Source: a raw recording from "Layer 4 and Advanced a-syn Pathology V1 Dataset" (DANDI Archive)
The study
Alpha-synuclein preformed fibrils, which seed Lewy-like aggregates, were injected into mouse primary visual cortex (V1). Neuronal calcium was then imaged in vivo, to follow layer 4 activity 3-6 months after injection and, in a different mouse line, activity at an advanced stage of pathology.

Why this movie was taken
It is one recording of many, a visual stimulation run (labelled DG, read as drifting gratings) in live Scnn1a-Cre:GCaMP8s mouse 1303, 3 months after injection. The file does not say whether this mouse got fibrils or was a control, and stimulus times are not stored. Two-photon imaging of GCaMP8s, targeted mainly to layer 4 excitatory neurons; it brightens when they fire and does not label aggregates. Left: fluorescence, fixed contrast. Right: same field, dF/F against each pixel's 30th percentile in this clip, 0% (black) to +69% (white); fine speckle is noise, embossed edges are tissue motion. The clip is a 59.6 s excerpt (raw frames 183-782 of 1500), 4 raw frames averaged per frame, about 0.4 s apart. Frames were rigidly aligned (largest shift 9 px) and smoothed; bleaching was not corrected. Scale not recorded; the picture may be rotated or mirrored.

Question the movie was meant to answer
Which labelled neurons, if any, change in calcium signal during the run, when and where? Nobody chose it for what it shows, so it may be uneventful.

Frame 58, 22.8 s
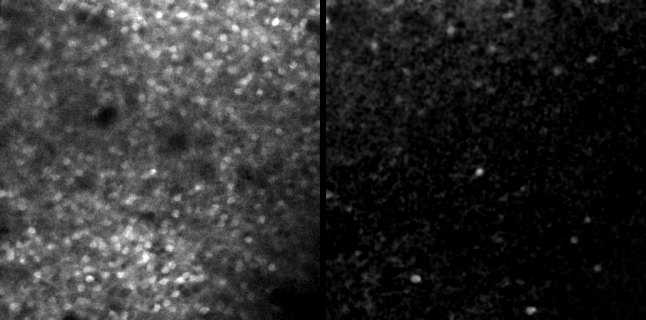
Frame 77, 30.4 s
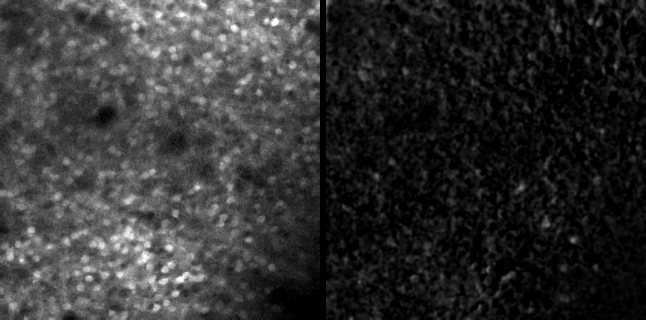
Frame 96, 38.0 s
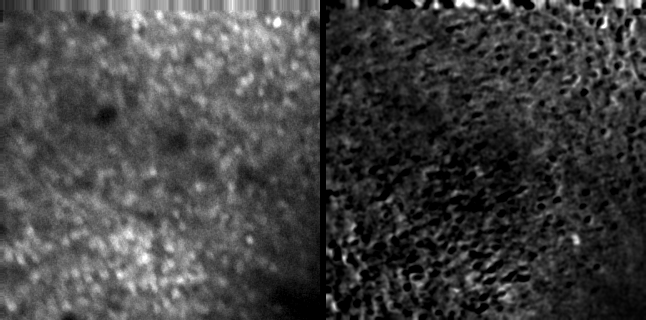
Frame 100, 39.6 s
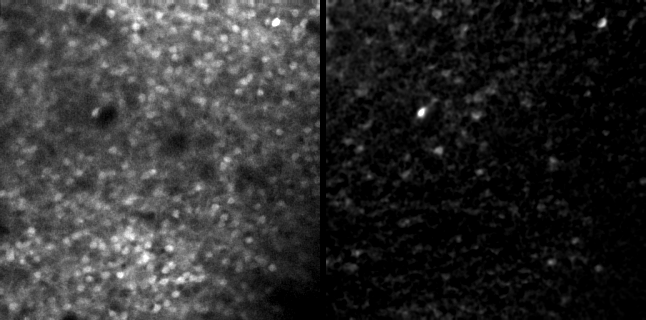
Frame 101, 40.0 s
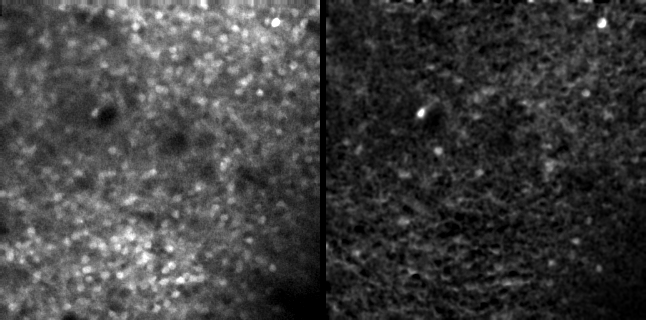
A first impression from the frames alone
The same scattered neurons appear to be recruited together twice, about 23 s apart, like a returning ensemble. Seen: the upper-edge cell and the upper vessel-side cell are both bright at 23.6, 25.2 and 27.2 s, and the same two positions are both bright at 47.6, 49.2, 50.8 and 52.4 s. The upper-middle soma and the central neuron are raised with them at 23.6-25.2 s and again at 47.6-52.4 s. The notes treat these as separate sets. Inference: the cells may share tuning or local connections, so a repeated stimulus or an internal state calls them back as a group. They outlast one 4 s cycle both times, which a single grating response would not explain simply.

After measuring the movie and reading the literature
Ten of eleven active cells return together
In one minute-long recording of mouse visual cortex, 10 of the 11 cells active at about 22-27 seconds were active again at about 48-52 seconds, more overlap than shuffled timing gives, but why they return was not testable and no other movie clearly repeats it.

What would decide the cause comes first: stimulus order, running or pupil records, and the other 900 raw frames are not available, so tuning, internal state and local connections cannot be separated. The data answer a narrower question: does the same set of cells come back?

In this clip it does, beyond independent timing. Ten of the 11 cells active from 22.4 s are active again from 48.0 s, when 28 of 83 cells are on. Searching all well-separated windows, p is 0.007 against circular shifts and 0.02 when each cell's and each window's activity totals are kept. A planted set of eight cells would usually be detected. The result depends partly on the named cells: without all five, p is 0.10. A pattern-correlation version does not beat shuffles (p 0.74). None of the five other movies repeats it clearly; one passes both tests, at a gap too short to separate from slow activity.

The cells are genuine. Soma-shaped signals return at identical pixels, alignment is steady, and only 2 of 26 nearby cells share both epochs. The upper-edge cell, the vessel-side cell and a soma at (124,29) are bright in both. The other upper-middle candidate (152,83) also overlaps both but is active at many other times, and the central cell mostly precedes the first epoch. Correlations of these two with the upper-edge cell are nonetheless moderate, 0.52-0.55, and nearer 0.7 once displaced frames are dropped, so they are loose rather than unrelated. 'Twice' is not quite right: the vessel-side cell has a clear extra epoch at 40-45 s, weakly joined by the upper-edge cell. Selecting one pair or triplet by eye is unsafe: the pair has p 0.08 and the triplet p 0.53 after accounting for the search.

A common drive is the likeliest account. Neuropil follows a 4.0 s rhythm in five grating movies and not in the spontaneous one, but the epochs outlast a cycle and no 24 s population repeat stands out. Brain movement comes at or before the vessel-side cell's epochs, yet a strong earlier bout recruited neither main cell, and the link is significant for only one of the trio. Locomotion effects on layer 4 are known (PMC5030095). Two months later the vessel-side cell was nearly silent, so stability is untested.

The nearest paper I opened, PMC8376248, already describes recurring, stable ensembles in layer 2/3 visual cortex. What remains is one example from a layer 4-targeted line, in a mouse whose treatment is unknown. That is modestly interesting and needs the full run.

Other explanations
1. Chance overlap of slow events chosen by eye (about 23%). For: A-B p 0.08 and triplet p 0.53 after selection, pattern correlation p 0.74, one movie out of six clear. Against: window-search overlap p 0.007 and 0.02; 33 triplets against 1.0.
2. Movement or arousal, one form of common drive. For: large image shifts at ~37-41 and ~45-47 s, and a small one at 21.6-22 s, come at or just before B's epochs; B follows motion by 3.6 s (r 0.40, p 0.02). Against: the strong 7-11 s bout recruits neither A nor B; A p 0.22, C2 p 0.49, uncorrected. PMC5030095 reports locomotion effects on V1 layer 4 excitatory cells.
3. Shared tuning to a repeated grating, the other form. For: a 4.0 s peak in neuropil of all 5 grating movies (weak in 16238871, 10% of power) and not in the spontaneous one; A and B onsets are about 23-24 s apart, near six cycles. Against: main epochs last 1.4-2.4 cycles, the extra epoch starts ~18 s after the first and ~5 s before the next, 4 s power in A and B is 2-3%, and the population lag test shows no 24 s peak (z 0.5), though that test is weak.
4. A locally connected ensemble (about 10%). Not excluded, no direct support.
5. Motion, focus or neuropil artefact (about 7%). Against: ring- or disc-shaped soma signal; alignment ~0.98 in both epochs; of 26 neighbours 12-40 px away only 2 are on in both epochs, and their median r with A, B and C2 is -0.16, -0.31, 0.06. For: neuropil at A peaks at 45.6 s (0.32) in heavily shifted frames, so its second onset time is uncertain.

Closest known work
Nearest: PMC8376248 (passages opened). Coactive ensembles in mouse visual cortex, spontaneous and grating-evoked, over half stable across days. Same: scattered V1 cells active together repeatedly. Differs: layer 2/3, long recordings, formal detection. Left as new: only a single example in a layer 4-targeted line in a fibril study.
PMC11015011 (passages opened): layer 2/3 ensembles during drifting gratings, with running recorded and stimulus times known.
PMC5030095 (passages opened): locomotion raises V1 excitatory activity during gratings, layer 4 similar to layer 2/3; does not study returning sets.
PMC8643497 (passages opened): fibril-seeded mice show higher pairwise correlation during whisking in layer 2/3 somatosensory cortex. Differs in region, layer and injection site; this mouse's group is unknown.

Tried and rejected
Different neighbours in the two epochs: rejected, same somata. My first reading, that chance selection explains most of it: weakened by checks, run after the first draft. Earlier overlap p values used fixed windows chosen after viewing and are not relied on; a check also counted a duplicate outline of A, as did my first A-B chance estimate (p 0.19, now 0.08). Fixed 24 s population repeat: not found. Five-month follow-up: B, C1 and D re-found with template r 0.86-0.93; B-C1 0.16, B-D 0.31, C1-D -0.45 against 0.70 at 3 months, with B too quiet to judge.
Processing: averaging 4 raw frames and smoothing blur timing to ~1 s but cannot make separate cells match. The 30th-percentile baseline applies to the display panel; my traces came from the fluorescence panel. The 60 s excerpt holds only two main events and could make two look special. Single plane, so no projection.

